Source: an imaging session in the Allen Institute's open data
# A thin band of fast-motion cells inside layer 2/3 of mouse visual cortex

Layer 2/3 of the visual cortex is usually treated as one population. In this mouse, fast motion split it apart. When stripes swept across the screen at 375 degrees per second, a minority of the excitatory neurons 210 to 235 µm below the surface responded strongly and reliably. Just 25 µm deeper, hardly any did. Most other neurons stayed silent or fell below their resting activity, and some burst when the stripes vanished. Slow stripes gave no hint of this arrangement.

The same cells were surprisingly indifferent to quantity. A sixteenfold rise in contrast changed which cells were active but barely changed their total activity. A shuffle of the feet raised that total as much as a long sprint did.

## The circuit and the experiment

Excitatory neurons in layer 2/3 of primary visual cortex receive input from layer 4, excite one another under strong local inhibition, and send their output to other cortical areas. Their wiring is known to vary with depth. Lower cells get more input from layer 4 and respond more robustly, while upper cells get a larger share from their own layer. These changes have been described as a smooth gradient (Weiler et al., 2022, Cerebral Cortex).

Here, excitatory neurons of the Cux2 lineage carried the calcium indicator GCaMP6f in a 100-day-old female mouse. Eight planes, each 400 µm square, were imaged 9.5 times per second for 63 minutes, at nominal depths from 85 to 260 µm. They held 637 neurons, counting cells that appeared twice only once.

The mouse had no task, so the session shows passive vision and says nothing about learning. She watched 1,093 two-second presentations of drifting stripes, called gratings, moving in eight directions. Two blocks varied contrast from 5 to 80% at a drift rate of 1 Hz. Two others held contrast at 80% and varied the rate from 1 to 15 Hz, or 25 to 375 degrees per second. Stripe width was fixed, so speed and flicker rate rose together. There were also 27 blank trials and six minutes of grey screen. She was free to run on a disc, and did so for 36% of the time, often faster than 50 cm/s.

"Activity" below means the fluorescence in a cell's clear calcium transients, as a percentage of its baseline brightness, averaged over time. Transients probably reflect bursts more than single spikes, and they were sparse: the median cell produced 0.6 per minute. In all, 499 cells were active, with at least ten transients, and 340 were tuned, responding differently to different gratings. Among the 267 cells tuned in the speed blocks, 79% responded over three times more to their best direction than to its opposite.

## Fast motion has its own depth

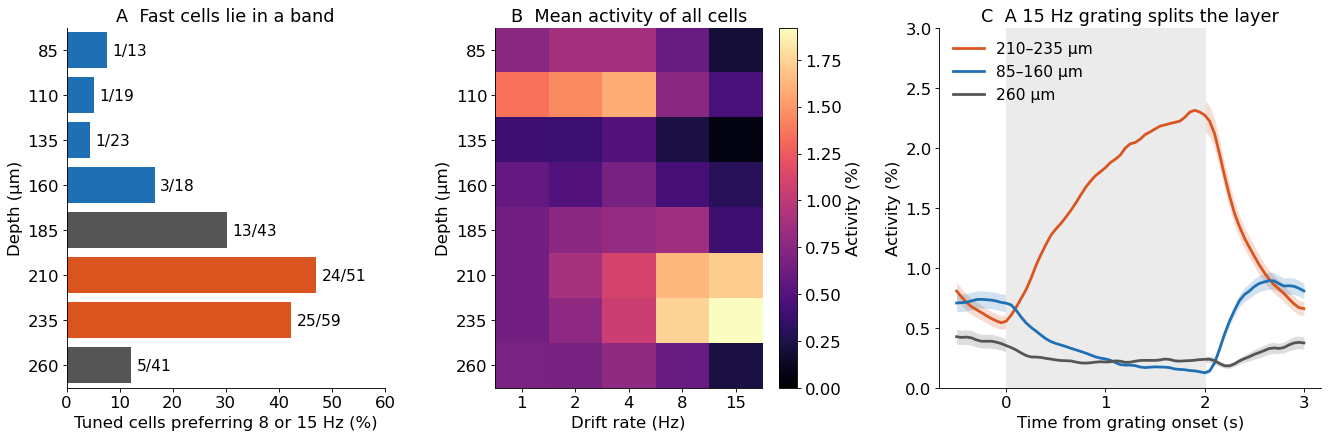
Seventy-three of those 267 cells preferred 8 or 15 Hz. These fast cells made up 8% of tuned cells at 85–160 µm, 30% at 185 µm and 45% at 210–235 µm. At 260 µm their share fell back to 12% (panel A). All 20 cells that preferred 15 Hz lay between 185 and 235 µm. None of 10,000 random reassignments of depth produced so strong a band at any level.

The two central planes of the band held 30% of all the neurons. They supplied 28% of the activity during 1 Hz gratings and 74% during 15 Hz gratings (panel B). Only about one in five of their cells signalled direction at 15 Hz, and ten cells produced nearly two-thirds of their activity. Even so, the direction of a 15 Hz grating could be read from these planes on 99% of trials, against 53% from the larger population at 85–160 µm. At 1 Hz those upper cells did well, reaching 91%.

Fast cells were also the most dependable cells in the layer. On trials not used to pick their best grating, the median fast cell responded to it 80% of the time, with activity of 22%. Slower cells responded 43% of the time, with activity of 8%. Fast cells covered all eight directions and were scattered among slower neighbours, which they resembled in size and resting brightness.

The band appeared in both speed blocks, over half an hour apart, and in both running and still trials. It persisted among the cells with the cleanest signals. In the neuropil, the mesh of axons and dendrites between cell bodies, the response to fast gratings also peaked at that depth. It cannot explain the cells' responses, which were far larger and differed in direction from cell to cell.

A simple gradient of input from layer 4 would predict still more fast cells at 260 µm, so the lower edge is the surprise. One guess is that the band marks a class of neurons, or a tier of incoming axons, belonging to a fast visual pathway. Primary visual cortex is known to send differently tuned signals to different higher areas (Matsui and Ohki, 2013, Frontiers in Neural Circuits), but the targets of these cells are unknown. The lower edge rests on a single plane, which could be close to layer 4.

## Fast motion suppresses other cells at every depth

As a group, the 237 neurons at 85–160 µm were suppressed by 15 Hz gratings (panel C above). Their activity fell from 0.72% before the grating to 0.17% in its last second, compared with 0.81% on blank trials. They began 0.26 transients per cell per minute during the grating, against 0.71 on blanks. Ten cells that were busy on the grey screen accounted for most of the fall, but the remainder also lost more than half their activity. The suppression occurred in both running and still trials.

It also reached deeper. Untuned cells inside the band fell from 0.52 to 0.07%, and those at 260 µm from 0.29 to 0.03%. In the band's average, the fast cells simply hid it.

When the grating vanished, the rate of new transients in the upper planes jumped to 1.42 per minute, about twice the blank rate. Twenty cells burst selectively after 8 or 15 Hz motion ended, and 13 of them lay in these upper planes.

It is tempting to conclude that the band shuts down the cells above it, but two observations argue against that. Trials with a stronger band response had no deeper suppression (correlation −0.06). And untuned upper cells were suppressed about equally at every drift rate, including slow rates at which the band was unremarkable. A better guess is that any strong grating recruits widespread inhibition, although inhibitory cells were not recorded. At slow rates, tuned upper cells would receive enough excitation to overcome it. At 15 Hz that excitation would fail and expose the inhibition. Rebound alone does not explain the bursts, because the similar suppression by slow gratings left little burst behind.

## Contrast changes which cells are active

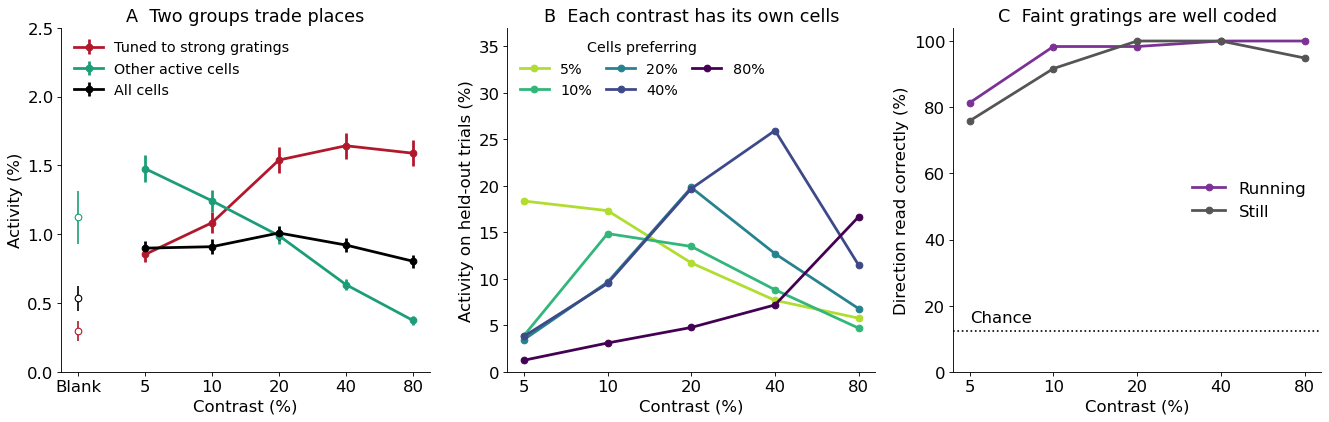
As contrast doubled in steps from 5 to 80%, mean activity across all cells was 0.90, 0.91, 1.01, 0.92 and 0.80%. Blank trials, on which the mouse ran less, gave 0.54%. At every contrast, about 4% of cells produced a transient on a given trial.

This steady total concealed an exchange (panel A). The 267 cells that were tuned to strong gratings in the separate speed blocks nearly doubled their activity between 5 and 80% contrast, from 0.85 to 1.59%. The other 232 active cells fell from 1.48 to 0.37%, a third of their level on a blank screen, with twenty cells supplying about 80% of the fall. The exchange took place during both running and stillness.

Individual cells often had a favourite contrast (panel B). Of 177 cells found to be tuned on half of the trials, 113 preferred a contrast below 80%. On the remaining trials, 91 of those again responded more to their favourite than to 80%, and the group's response was more than twice as large. The population pattern that signalled direction at 5% contrast correlated only 0.33 with the pattern at 80%, after allowing for noise. Yet faint gratings were well represented. Their direction could be read on about 80% of trials at 5% contrast and 95% at 10% contrast, where chance is 12.5% (panel C).

The constancy had limits. In the first half second, the rise in activity was twice as large at 80% as at 5% contrast. The neuropil response grew from 1.5% at the lowest contrast to 2.6% at 40% contrast. The cells' whole fluorescence response, small signals included, grew by a quarter to a half over that range. Both fell back at 80%. Stronger gratings therefore seem to deliver more initial drive, which is not sustained.

Inhibition that grows with contrast is a likely cause. Millman et al. (2020, eLife) found that somatostatin interneurons respond to high contrast, whereas VIP interneurons, which inhibit them, respond to low contrast. They also found many low-contrast excitatory cells in layer 2/3, as here. Their slight bias toward front-to-back motion was not detectable in this mouse: 11 of the 62 cells preferring 5 or 10% contrast chose that direction, where about 8 would by chance.

## Movement acts more like a switch than a speedometer

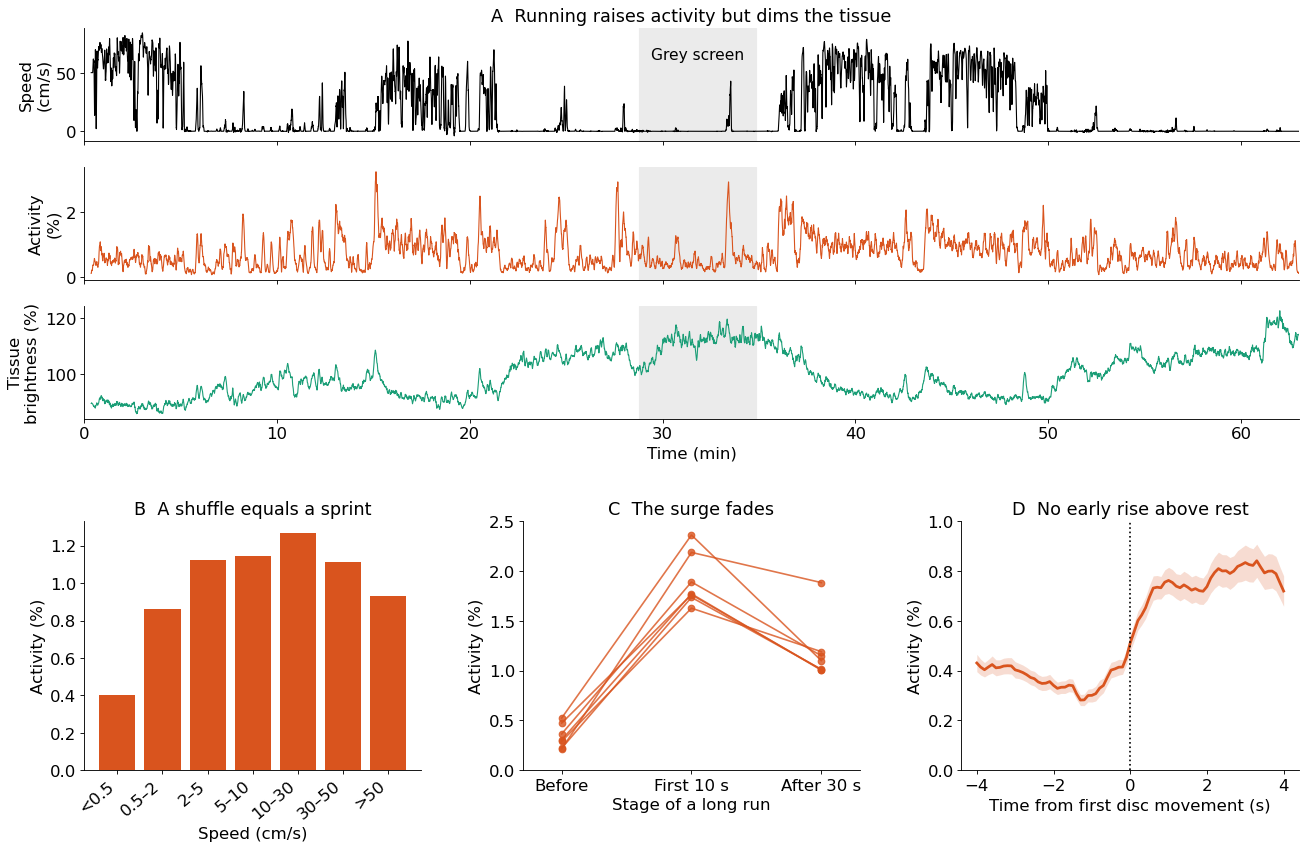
**A shuffle was enough.** Population activity was 0.4% when the mouse was still and 1.1% when she moved the disc at only 2–5 cm/s. It reached 1.3% at 10–30 cm/s and was 0.9% above 50 cm/s (panel B). That last decline owed much to an opening sprint during which the cells were quiet; without it, the fastest running gave 1.1%. Gratings were not required. In the brief movements made during the grey screen, slow shuffling raised activity from 0.45 to 1.3%.

Time since setting off mattered more than speed. In seven long runs that began from rest, activity rose from 0.34% to 1.9% in the first ten seconds of running. After half a minute it averaged 1.2%, and it fell in all seven (panel C). At matched speeds, activity more than a minute into a bout was about 45% lower than in its first 15 seconds. Sprints came mostly late in a bout, which hid a modest effect of speed: at the same stage, sprinting gave 14–28% more activity than shuffling.

Cholinergic axons in visual cortex are known to signal whether a mouse is moving better than how fast (Yogesh and Keller, 2024, eLife). But in that study layer 2/3 cells became active before the axons, and stimulating the axons did not enlarge their responses, so the switch may have another source. The early surge may be a passing wave of arousal, but without pupil measurements arousal cannot be separated from movement.

**Individual cells took different shares.** Movement raised activity in 212 of the 499 active cells and lowered it in 23, after allowing for the grating shown and for slow drift. About 12 would be expected in each direction by chance. The weak dependence on speed was partly a cancellation. Allowing for time into a bout and leaving out the opening sprint, 48 cells grew more active with speed and 46 grew less active. Cells tended to keep their relation to running between the two halves of the session (correlation 0.44).

Running multiplied the response to the best grating 2.8-fold among 221 cells preferring 1–8 Hz, and 170 of them gained. The cells preferring 15 Hz were a possible exception, though they had few running trials. Only 9 of 19 gained, and their summed response was unchanged. Strong visual drive alone does not explain this, since equally driven slower cells nearly doubled their responses. The readout of direction in the contrast blocks had little room to improve, being 92% correct in stillness and 95% in running.

**The cells gave little warning of a start.** The mouse began to move 84 times after at least five seconds of rest. Activity seemed to rise before the disc reached 1 cm/s, but she had typically begun to nudge it half a second earlier. In the half second before that first nudge, activity was 0.41%, no different from the 0.39% a few seconds before. It rose to 0.70% in the two seconds afterwards (panel D). Activity beforehand did not distinguish the 19 starts that grew into runs from those that petered out. Transients did dip by about a fifth one to two seconds before movement, and then recovered. This dip was absent from the cells' overall fluorescence and remains tentative. The layer appears to be told about movement at roughly the moment it begins.

**Long runs darkened the tissue.** The resting glow of the cortex brightened by about 5% as a run began, then sank (panel A). After sustained running, the neuropil was 13% dimmer than after sustained rest. The loss grew from 8% at 85 µm to about 14% at 210–235 µm. It developed and reversed over a minute or more, repeatedly, so bleaching cannot explain it. It affected 631 of the 637 cell bodies, including all 31 that never produced a transient. Judged by average fluorescence alone, 92% of the cells would have appeared to be suppressed by running. What running increased was transients; steady background firing could have fallen unseen.

So universal a change is probably optical or metabolic. Blood vessels absorb light and are known to alter two-photon signals even from a fluorescent protein that does not sense calcium, though by only about 1% at the onset of running (Yogesh et al., 2025, eLife). Increased blood volume is one guess here, and a shift in focus, in pH or in resting calcium could contribute.

## Four unusual cells

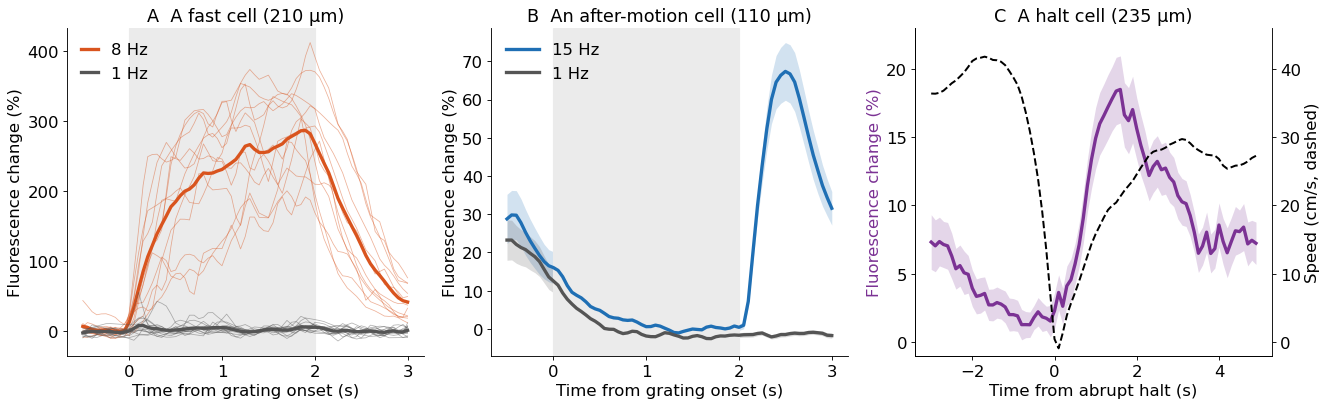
The most strongly driven fast cell, at 210 µm, more than tripled its brightness for one oblique direction at 8 Hz (panel A). It responded on all 12 presentations, with a mean increase of 233% and never less than 136%. Directions 45 degrees to either side gave about 1%. Its best direction at 1 Hz gave a few percent in the speed blocks and about 20% in the contrast blocks. Slow gratings alone would have revealed at most a tenth of its range.

A cell at 110 µm carried two messages. During a grating it was selective, preferring one direction at 4 Hz. But it also burst after fast motion in any of the eight directions, peaking about half a second after the screen turned grey (panel B). It did so after 63 of 110 gratings at 15 Hz and after none of 109 at 1 Hz. A motion aftereffect should depend on direction, so a response to the end of rapid flicker fits better.

Two cells at 235 µm had no detectable tuning to gratings but divided the mouse's behaviour between them. One was a running cell, active for 23% of the time above 50 cm/s and 0.3% of the time at rest. The other was active for 24% of the time at 2–10 cm/s, but only about 1% at rest or in a sprint. It was active after 54 of 98 abrupt halts, while nearby cells did not respond. It peaked 1.6 seconds later, when the mouse had usually set off again (panel C). It may follow a change of posture or gaze that accompanies hesitant stepping.

## What this adds up to

In this one patch of one mouse, strong gratings seem to bring broad suppression, through which a few well-matched cells break out. Contrast, direction and speed decide which cells those are, while movement largely sets the overall amount of activity. For fast motion, the cells that break out lie mostly within about 50 µm of depth. Whether that band is a general feature of visual cortex needs other animals. If it is, two experiments imaging "layer 2/3" only 25 µm apart could reach opposite conclusions about how well it sees fast motion.

